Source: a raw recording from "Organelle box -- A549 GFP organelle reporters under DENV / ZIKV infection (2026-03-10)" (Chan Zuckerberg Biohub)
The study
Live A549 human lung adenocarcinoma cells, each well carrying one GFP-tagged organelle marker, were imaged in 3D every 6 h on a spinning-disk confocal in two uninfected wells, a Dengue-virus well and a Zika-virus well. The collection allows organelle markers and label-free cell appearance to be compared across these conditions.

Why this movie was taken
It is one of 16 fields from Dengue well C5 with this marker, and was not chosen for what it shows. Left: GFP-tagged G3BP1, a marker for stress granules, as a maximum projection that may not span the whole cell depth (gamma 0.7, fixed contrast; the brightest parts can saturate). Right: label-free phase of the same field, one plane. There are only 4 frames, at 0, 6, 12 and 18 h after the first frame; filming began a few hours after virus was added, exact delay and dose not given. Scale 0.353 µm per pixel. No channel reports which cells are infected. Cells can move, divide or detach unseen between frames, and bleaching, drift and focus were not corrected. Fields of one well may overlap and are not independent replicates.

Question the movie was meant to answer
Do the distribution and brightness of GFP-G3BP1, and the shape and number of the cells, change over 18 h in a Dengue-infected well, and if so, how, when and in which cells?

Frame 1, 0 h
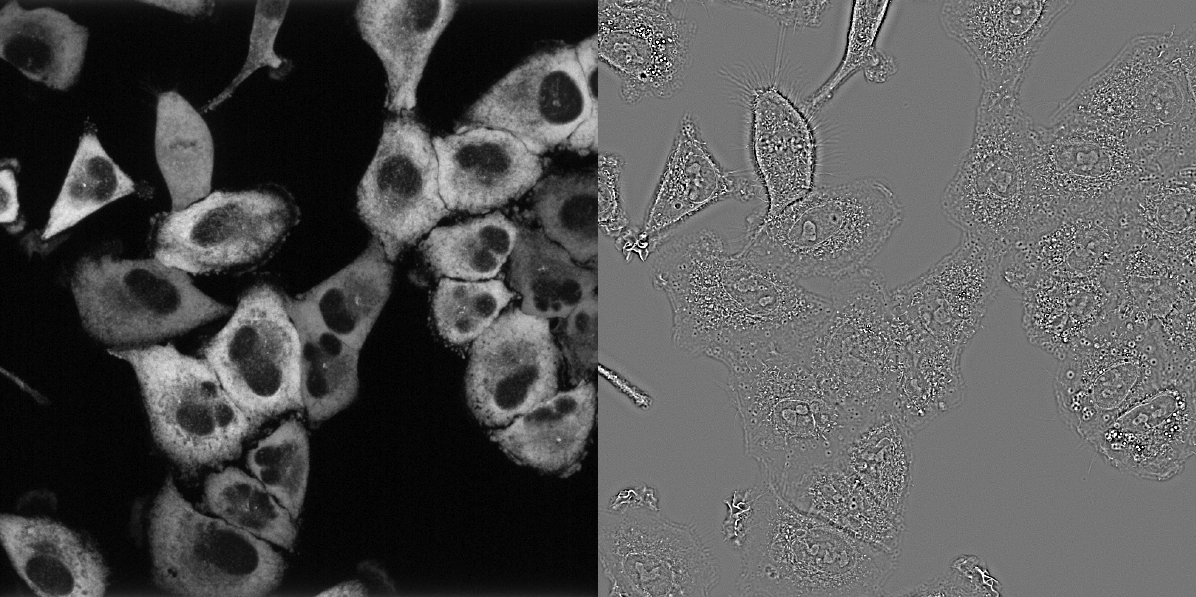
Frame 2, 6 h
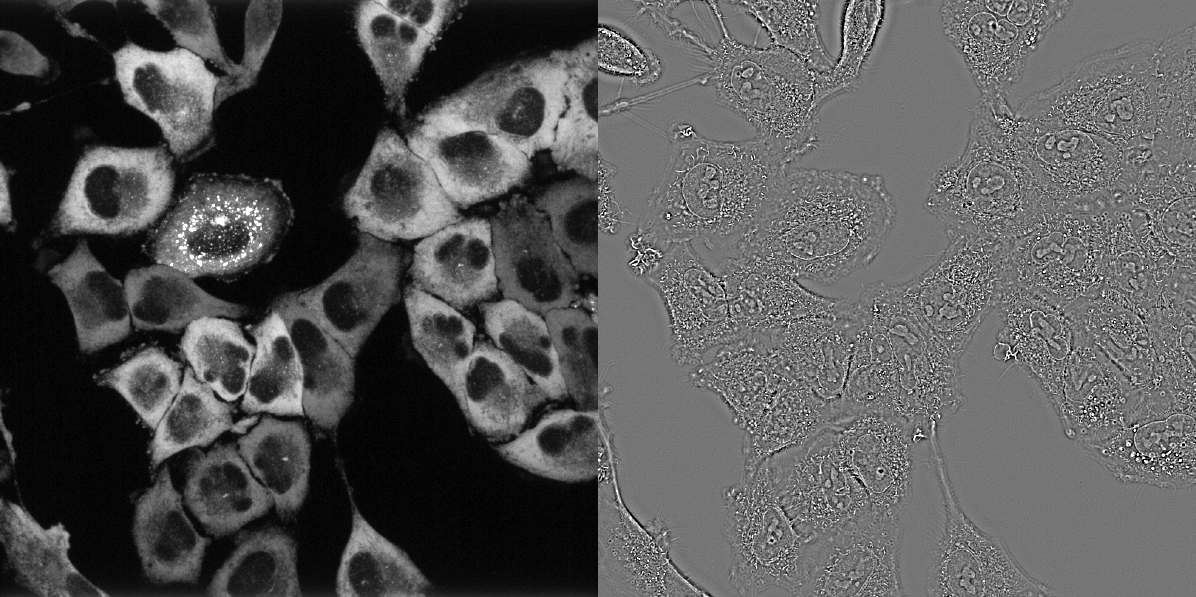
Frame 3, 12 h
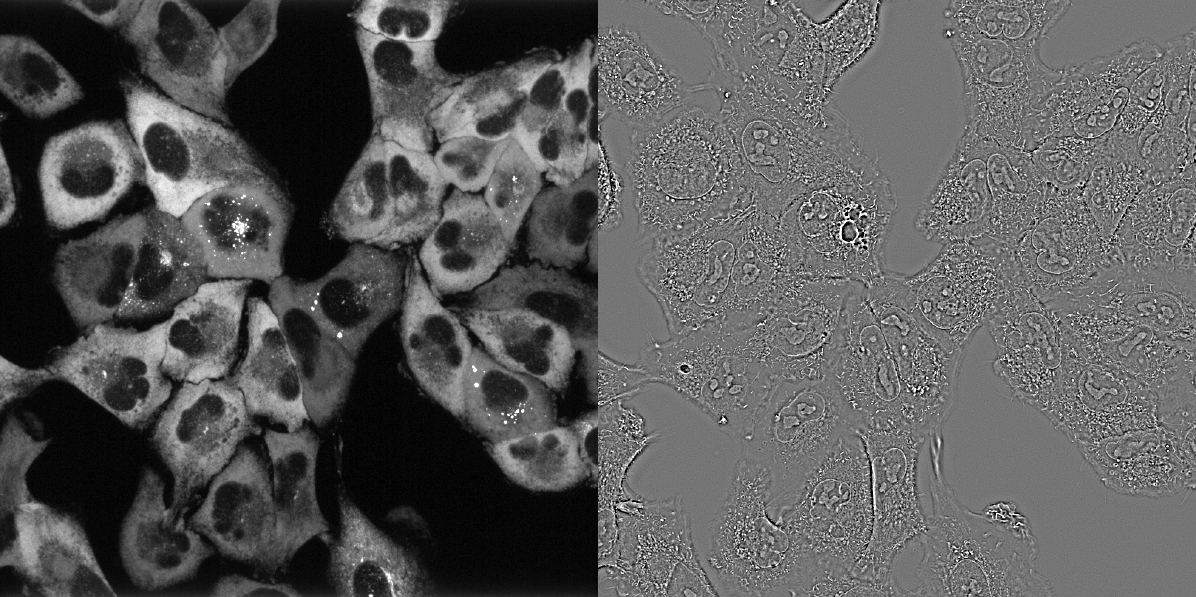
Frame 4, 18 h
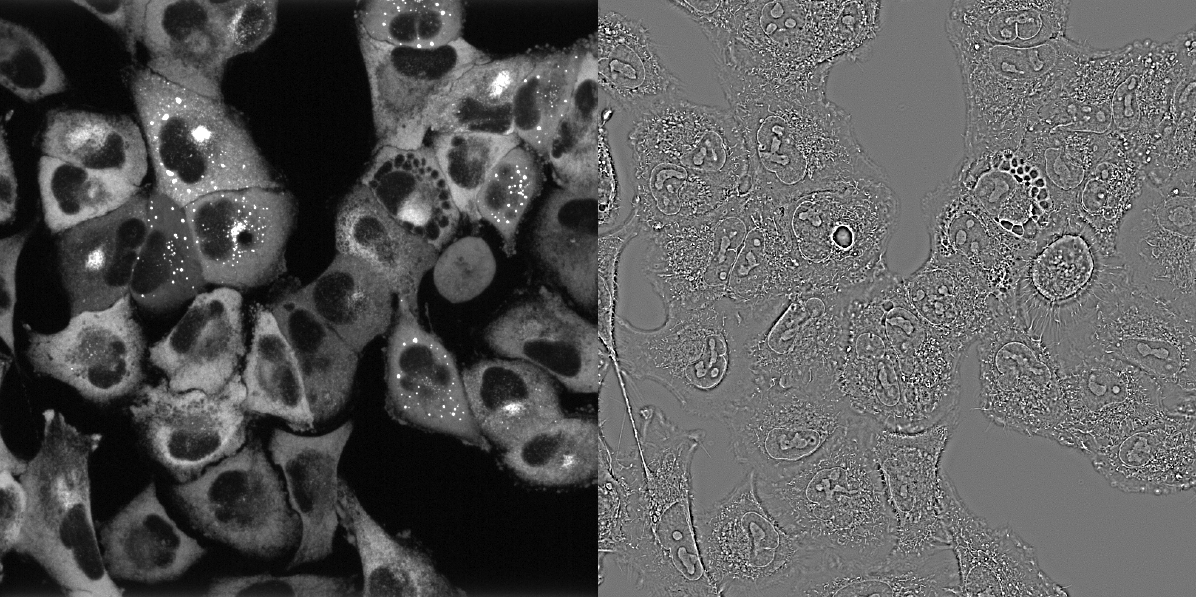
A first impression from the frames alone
The G3BP1-poor zone beside the nucleus appears to become the G3BP1-rich patch. At 6 and 12 h the bright left cell has a rounded zone in the concavity of its nucleus that is dimmer than the surrounding cytoplasm, as expected where organelles displace cytosolic protein. At 18 h each of the two cells in its place has a G3BP1 enrichment beside an indented nucleus, in the equivalent position. The left dim cell also has a dim juxtanuclear area at 12 h and a bright patch at 18 h. The same compartment may therefore switch from excluding to retaining G3BP1, which simple crowding or cell thickening would not readily produce. Possible causes (inference): binding to RNA or viral protein on remodelled perinuclear ER, granule transport toward the centrosome, or an aggresome-like body. The notes describe the patches but not this reversal of contrast.

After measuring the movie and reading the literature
Dim pocket beside nucleus becomes bright with G3BP1
In about eight cells or parent cells from dengue- and Zika-exposed wells, a pocket beside the nucleus that held little of the RNA-binding protein G3BP1 later contained a bright G3BP1 patch, while none of 18 uninfected pockets measured at 18 h held such a patch.

What could not be tested comes first: no marker shows infection, viral RNA, ER or centrosome, there is no free fluorophore, and only projections are available. Cause and mechanism are therefore untested.

A549 cells usually carry a pocket beside the nucleus where organelles crowd and cytosolic G3BP1 is dim. This is normal: an uninfected cell stayed at 0.49-0.54 of its periphery for 18 h, and most of 18 uninfected zones at 18 h are below their surroundings; the two above 1 (1.12, 1.16) are a tiny spot and a misplaced disc.

In the dengue field the pocket can later become bright. The dim left cell went 0.33, 0.59, 6.7, its zone rising sixfold while its periphery halved. The cell above went from 0.31 to at least 2.7. The bright left cell (0.30, 0.46) was replaced by two probable daughters: one patch at 2.55, but the other core only 0.88 of periphery, within a collar of 0.47. So the first reader's claim holds fully for one of those two.

Across four infected fields I selected 21 valid patches at 18 h; 20 exceed the local 90th percentile. Ten, from eight cells or parent cells, had a clear earlier dim zone. Seven did not (one already a patch, two with granules, four ambiguous) and four could not be followed. Only four keep a distinct dim collar. Some dim zones in infected fields stay dim. The reversal is thus real in some cells, not a rule, and selection by eye gives no frequency. An automatic detector did not separate conditions before 18 h.

Projection or thickness could mimic part of a gain. It would hardly give a sixfold rise beside a falling periphery, but it is not formally excluded. Saturation makes the highest ratios lower bounds. Six-hour gaps and division weaken identity.

The best reading, about even odds, is recruitment of G3BP1 to a flavivirus replication compartment. Zika and dengue-2 build a toroidal ER compartment beside a bean-shaped nucleus around the centrosome, and G3BP1 associates with Zika replication complexes and with dengue RNA. Against it: the missing markers, the patches without a preceding dim zone and the two that began with granules. The main rival, gathering of granules or RNase L-dependent bodies, stands at about 30%.

The record has no paper. The nearest known result is G3BP1 at Zika replication sites (PMC6613768). What is left as new is the live order, poor then rich, in dengue- and Zika-exposed cells. Staining for dsRNA, NS3, ER and gamma-tubulin, with cycloheximide and nocodazole, would decide.

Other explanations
1. Gathering of small stress granules or RNase L-dependent G3BP1 bodies near the centrosome (about 30%). For: mottled patches; 2 of 21 had granules in that cell at 12 h; A549 form RNase L-dependent G3BP1 bodies (PMC10830107). Against: some patches are smooth and sharply bounded in cells without granules.
2. Aggresome-like body at the centrosome (about 12%). For: position. Against: 0 of 18 uninfected zones with the same tag hold one. Infection-induced aggregation is not excluded.
3. Thickness, focus or projection depth (about 5%). Against: dim left cell's zone rises sixfold while its periphery halves; no consistent phase-texture change. No z-stack or free fluorophore to exclude it.
4. Different cells compared (about 3%). Applies most to daughters and the upper-right cell; weak for the dim left and top cells, which keep position and neighbours from 12 to 18 h.

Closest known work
Nearest: PMC6613768 (opened passages): G3BP1 colocalizes with dsRNA and envelope and co-purifies with replication complexes in ZIKV-infected Huh7. Same protein; different cell, mainly ZIKV, fixed at one time; earlier depletion at the site not described in passages read.
PMC8699624 (opened passages): ZIKV and DENV-2 toroidal ER viroplasm, concave nucleus, centrosome/Golgi core. Same place and shape; no hit for G3BP.
PMC4081823 (opened passages): G3BP1 colocalizes with DENV-2 RNA, in cytoplasmic puncta, Huh-7; interaction with sfRNA tested. Same virus and protein; not a juxtanuclear patch.
PMC10754076 (opened passages): live ER convergence into perinuclear ZIKV compartments, DENV similar; no G3BP hit.
PMC10830107 (opened passages): G3BP1 condensation of WNV/ZIKV RNA; granules.
PMC12282152 (abstract only): an arterivirus recruits G3BP1 to replication sites.
Left as new: the live order, poor zone first and rich patch later, in dengue- and Zika-exposed A549.

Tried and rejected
Automatic island detectors, checks: dominated by cytoplasmic strips, did not separate conditions. Third detector, islands at 0, 6, 12, 18 h: DENV_3 3, 7, 9, 17; DENV_0 3, 10, 0, 11; DENV_13 6, 0, 7, 11; ZIKV_6 1, 6, 8, 18; U1_5 1, 0, 0, 0; U2_14 3, 7, 8, 4. Uninfected U2_14 at 12 h (8) equals ZIKV_6 (8) and exceeds DENV_13 (7) and DENV_0 (0): the detector alone does not separate conditions before 18 h. By eye the uninfected hits are strips, edges and small spots. Bad discs: one ZIKV reference at 12 h off the cell (its 1.35 rejected; about 0.68 with the other reference), ZIKV 18 h 5.7 overestimated by dim references; one infected and two uninfected discs misplaced. Not counted: dim zones in infected fields that stay dim at 18 h; several do, so the change is not universal.

